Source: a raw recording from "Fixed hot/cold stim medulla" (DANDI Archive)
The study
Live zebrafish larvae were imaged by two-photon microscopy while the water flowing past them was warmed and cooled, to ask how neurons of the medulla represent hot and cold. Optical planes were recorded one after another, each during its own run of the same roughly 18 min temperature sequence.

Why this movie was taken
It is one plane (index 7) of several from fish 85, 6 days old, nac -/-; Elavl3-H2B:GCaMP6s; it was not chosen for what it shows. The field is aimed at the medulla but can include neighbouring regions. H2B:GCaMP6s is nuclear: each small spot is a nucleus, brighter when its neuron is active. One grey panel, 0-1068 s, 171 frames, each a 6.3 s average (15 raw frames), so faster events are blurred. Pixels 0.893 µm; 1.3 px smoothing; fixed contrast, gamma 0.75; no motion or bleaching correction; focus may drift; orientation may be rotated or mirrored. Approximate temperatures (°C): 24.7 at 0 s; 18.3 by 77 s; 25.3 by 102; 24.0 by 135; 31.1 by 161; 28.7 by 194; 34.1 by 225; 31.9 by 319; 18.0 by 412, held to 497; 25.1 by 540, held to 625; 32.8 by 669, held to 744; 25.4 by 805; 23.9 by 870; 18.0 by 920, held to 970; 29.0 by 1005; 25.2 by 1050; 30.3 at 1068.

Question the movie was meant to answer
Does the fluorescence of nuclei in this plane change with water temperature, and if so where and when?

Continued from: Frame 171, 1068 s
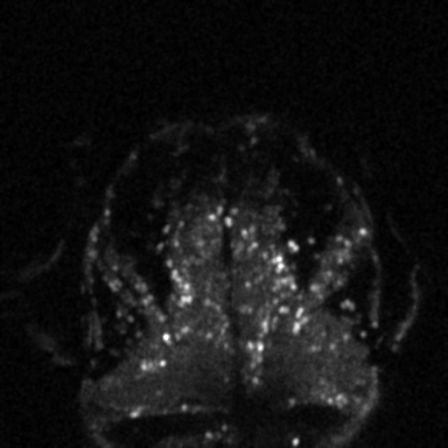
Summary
Skin thermosensory neurons probably relay water temperature to these hindbrain cells, whose firing raises nuclear calcium. Fast cooling gave the most repeatable response. At 19-75, 339-408 and 873-917 s, neurons in the lateral arms and wings generally led and the medial columns filled in near 18-20 °C, with much the same nuclei at 75 and 917 s; cooling at about 773-798 s, ending warmer, recruited far fewer. During 18 °C holds, many column and junction neurons adapted, while some lateral-pocket neurons, above all a close pair on one side, kept firing until rewarming silenced them (about 515 and 980 s). Surges at 484 and 961 s, with cold water and stable tissue, re-engaged the cold set.

Mirror-placed column pairs stood out in warming after cold (88-107, 528-534, 993 s) and at 157-163 s, although some also fired late in cold. Sustained heat recruited the arm-junction clusters tens of seconds late (about 245-345, 704-773 s). Fast warming also coincided with brief, widespread activity (151, 214, 653, 1068 s), which suggests arousal or swimming mixed, at 151 s, with tissue displacement. A burst at a steady 25 °C (584 s) resembled the one at 151 s, so not all activity here needs a temperature change.

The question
Partly. Nuclear fluorescence changes with temperature, and cooling is the clearest case: arms, pockets, wings and columns brighten on both sides in repeated coolings while the broad band's centre stays mostly dim (57-75, 377-408, 886-917 s; the 446 s frame shows the persistent cold set). The delayed junction response to heat is moderately supported (276 and 729 s). The rewarming pairs (993 s) are less certain, because the brain slides several micrometres with each warming.

The bursts at 653 and 1068 s recruit nearly the same cells in similarly placed tissue, so a heat-linked event is likely; those at 151 and 584 s vanish within one average as outlines change and remain ambiguous. Cold can also raise hindbrain calcium non-selectively: gradual cooling to 11 °C produced a calcium surge there in other larvae (PMC8996001), although adaptation and selectivity here argue for neural responses. Without motion correction, full cell tracking or swim recording, rate, level, arousal and focus cannot be fully separated, nor regions assigned.

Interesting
1. A close pair of lateral-pocket neurons stays bright through most of both 18 °C holds, with a dip near 465 s, while other pocket cells fade partly in the longer hold. They could keep a lasting cold signal available to behaviour. I am fairly confident of the persistence, less so of its cause; one of them also brightens at 584-591 s. Cold holds of several minutes, with swimming recorded and then trigeminal input ablated, would test this.

2. Junction clusters respond to heat only after a long delay and fade on cooling. Recurrent circuits may integrate heat, perhaps to drive escape or state changes. Confidence is moderate, with two exposures and one side weaker in the second. Heat steps of varied height and duration, with volumetric imaging and a calcium-insensitive nuclear marker, would separate integration from focal drift.

3. Midline neurons in the broad band emerge late in both 18 °C holds (484-490 and 930-955 s) and outlast the start of rewarming. They might signal accumulated cold or internal state. Confidence is low, because similar cells also glow in the warm bursts at 653 and 1068 s. Varying hold length while tracking the cells in 3D and monitoring arousal would test this.

